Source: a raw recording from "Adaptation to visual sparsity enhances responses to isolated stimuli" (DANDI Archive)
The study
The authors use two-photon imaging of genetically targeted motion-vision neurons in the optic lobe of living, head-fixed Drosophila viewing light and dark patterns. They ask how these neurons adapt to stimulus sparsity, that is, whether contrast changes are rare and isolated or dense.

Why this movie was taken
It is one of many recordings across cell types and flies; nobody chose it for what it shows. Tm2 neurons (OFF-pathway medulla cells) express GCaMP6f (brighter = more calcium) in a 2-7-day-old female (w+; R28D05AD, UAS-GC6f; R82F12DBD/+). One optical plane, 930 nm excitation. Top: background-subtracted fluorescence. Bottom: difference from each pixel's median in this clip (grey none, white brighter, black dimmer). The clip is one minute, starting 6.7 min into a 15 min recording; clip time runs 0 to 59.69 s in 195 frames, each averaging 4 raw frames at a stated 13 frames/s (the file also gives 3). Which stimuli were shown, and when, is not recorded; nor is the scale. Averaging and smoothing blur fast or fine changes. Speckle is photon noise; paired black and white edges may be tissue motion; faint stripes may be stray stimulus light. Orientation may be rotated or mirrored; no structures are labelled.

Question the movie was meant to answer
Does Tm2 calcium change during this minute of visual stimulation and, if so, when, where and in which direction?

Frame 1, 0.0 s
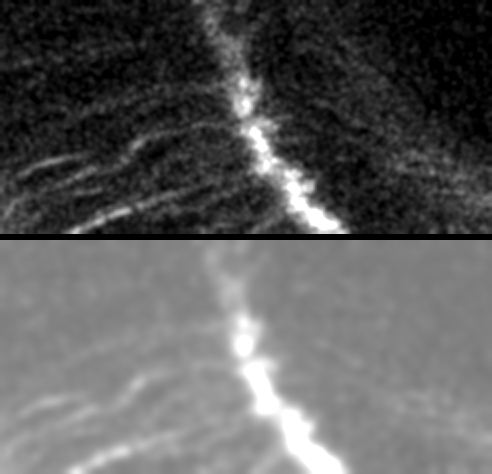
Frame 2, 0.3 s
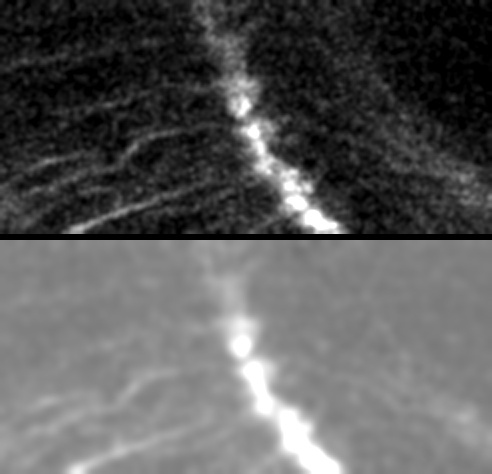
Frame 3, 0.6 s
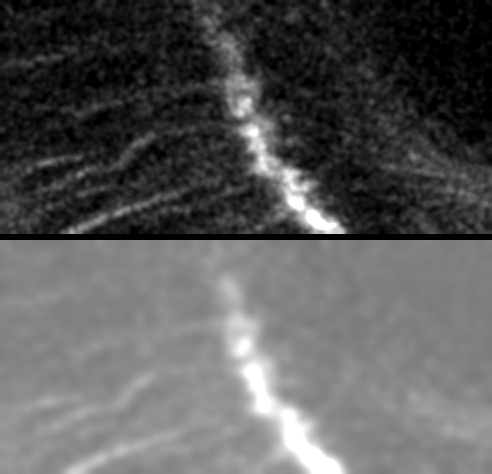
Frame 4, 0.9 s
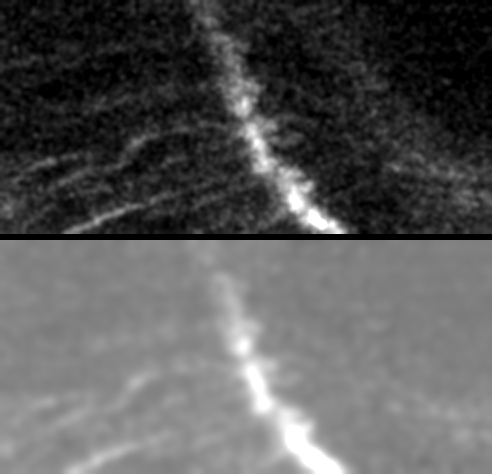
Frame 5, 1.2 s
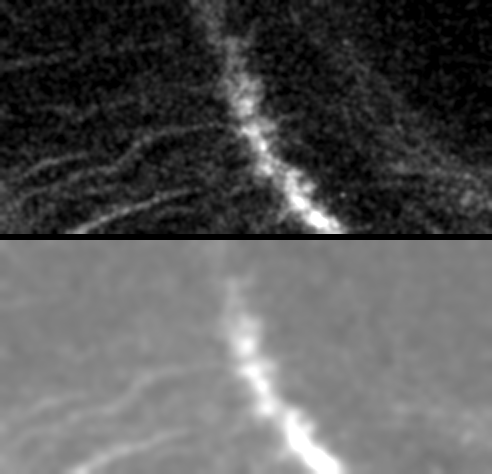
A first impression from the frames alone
A shared calcium elevation decays smoothly over several seconds, much slower than GCaMP6f turns off. The row opens well above its clip median and loses the excess smoothly: about half by 2.5 s, about 11% left at 7.4 s, about 2% by 15 s, close to one exponential of about 3.4 s (notes). In other work Tm2 responses to darkening are fairly transient and GCaMP6f usually decays in well under a second or so. One slow process shared by many columns could be adaptation of L2 or Tm2 drive, a slowly fading stimulus, a wide-field modulatory or inhibitory process, or lingering calcium (stores, mitochondria, indicator buffering). The frames cannot choose among these. The onset precedes the clip, and if the file's other frame rate is right the decay is about four times slower still.

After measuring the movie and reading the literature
Slow shared calcium decay across Tm2 row
In one fly, a row of Tm2 nerve cells and their axons starts the clip several times brighter than rest and fades over about ten seconds, slower than six brief events in two other flies but not clearly slower than those flies' opening signals; the cause was not recorded.

What cannot be tested comes first: the onset, the stimulus and a matched long activation are all missing, so the cause of this decay is inferred.

Tm2 cells carry darkening signals from the lamina into the fly's OFF motion pathway. Here a row of Tm2 arbors and the axons joining it begin bright and fade together. The row falls from 549 to about 118 raw units with a time constant of 3.31 s, 3.21 s on unclipped pixels and 3.38 s after registration. All 17 testable bins along the row fall, with local constants from 1.7 to 5.7 s; 9 of 9 axon segments picked without reference to the early signal also fall. The process is shared but not uniform.

Two of my first numbers were selection-biased. Axons chosen by late brightness start 3.2 times, not 7.1 times, above rest and decay with 2.6 s, and the neighbouring band starts 1.41, not 1.18, times higher. The contrast between row and band still argues against laser power, bleaching or gross focus. Slight axial movement remains possible, since the tissue shifts 2-3 pixels at 4.6-8.3 s.

Is it unusually slow? Six of six well-fitted brief events in two other Tm2 flies decay in 0.2-1.2 s, and the indicator's off-rate in fly photoreceptors is about 200 ms, so the indicator alone is unlikely to set 3.3 s. Against this, both Tm2 flies open with humps decaying at 2.4 +- 1.2 and 2.5 +- 1.0 s. These overlap the present value, so 'much slower' holds only against brief events. None of five movies repeats the decay to a flat baseline; four are first minutes and do not test the same phase.

Afterwards the row shows no event. Injected row-wide events of 20% were always found, 10% seldom. All five other movies keep fluctuating. This fits a visual change before the clip followed by a static screen, at about 50%. L2, an input to Tm2, returns to baseline within 10 s of a luminance step (PMC8967382), a close precedent. A fading drive, slow calcium clearance or a network event remain open. No stray-light step was found, but background subtraction makes that test weak.

Averaging four frames or smoothing cannot make a 3 s decay (inference). The excerpt did cut off the onset. At 3 frames/s the recording would last 67 min, so 13/s is preferred.

The dataset record does not describe this; the paper was unavailable. What remains new is one Tm2 decay in one fly. The reader described it correctly, but its mechanism is unresolved and it may be ordinary.

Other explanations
1. Stimulus or synaptic drive itself fading (about 18%). For: stimulus unknown. Against: no change in row-stripe power; background variance falls only 143 to 125, explainable by neuropil signal. Not excluded.
2. Slow calcium clearance or buffering after long strong activation (about 17%). For: near-exponential course; fly photoreceptors recover with t1/2 about 1 s, and slower in exchanger mutants, against a GCaMP6f off-rate of about 200 ms (PMC5472182). Against: 6 of 6 brief Tm2 events fall faster, but they are not duration-matched; amplitude-tau correlation weak (r = 0.34). A matched long activation is missing.
3. Network-wide event, neuromodulation, seizure-like event or failing preparation (about 10%). For: silence afterwards. Against: nothing direct; no onset or behaviour to test.
4. Imaging artefact (about 5%). A 2-3 px shift occurs at 4.6-8.3 s and drift reaches 2.8 px by the end, but registration leaves tau unchanged. Laser power or bleaching would scale everything alike; row is 4.4-fold, whole band 1.41-fold. No reference fluorophore, so slight axial movement is not excluded, especially in axons and band.
Frame rate: 13/s favoured by the stated 15 min length (3/s gives 67 min) and by fast events elsewhere; inference, not a log.

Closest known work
Nearest opened: PMC8967382 (passages): GCaMP6f in L2 is transient to luminance steps and back to baseline within 10 s. Same: OFF pathway, indicator, about 10 s. Differs: L2 not Tm2, known stimulus. What is left as new: only a measured Tm2 fall of about 3.3 s in one fly with unknown trigger.
PMC8371135 (passages): Tm9 sustained, Tm4 transient to full-field OFF; no Tm2 decay constant in passages seen. PMC5472182 (passages): photoreceptor GCaMP6f recovery and off-rate; other cell. PMC5138832 (passages): GCaMP decay rates 1-5 per s at 20 C. PMC7485980 (passages): L2 calcium in dark, light and serotonin; not Tm2. PMC13211874 (passages): C2/C3 inhibition; no Tm2 decay seen. Tried but not available: PMC3694283, PMC4243710, PMC7003801, PMC5606228. Reiff 2010 on L2 is from memory, not opened.

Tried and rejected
Clipping as cause: unclipped pixels give the same tau. Movement as cause: registered frames give 3.38 s. Global power or bleaching: band does not follow. Two exponentials: no useful gain for whole row. Processing: averaging four frames (0.31 s) cannot turn a decay under 1 s into 3.3 s, spatial smoothing does not act in time, and background subtraction removes at most a common offset (inference); projection is not involved (one plane). Excerpting did hide the onset and preceding stimulus, and may have favoured an active minute; clip choice by activity is unknown.
Dropped: 'much slower than other Tm2 activity' (2 of 2 opening humps overlap); axon excess of 7-fold (selection-biased); band 1.18-fold (selection-biased); one identical time constant everywhere (range 1.7-5.7 s).

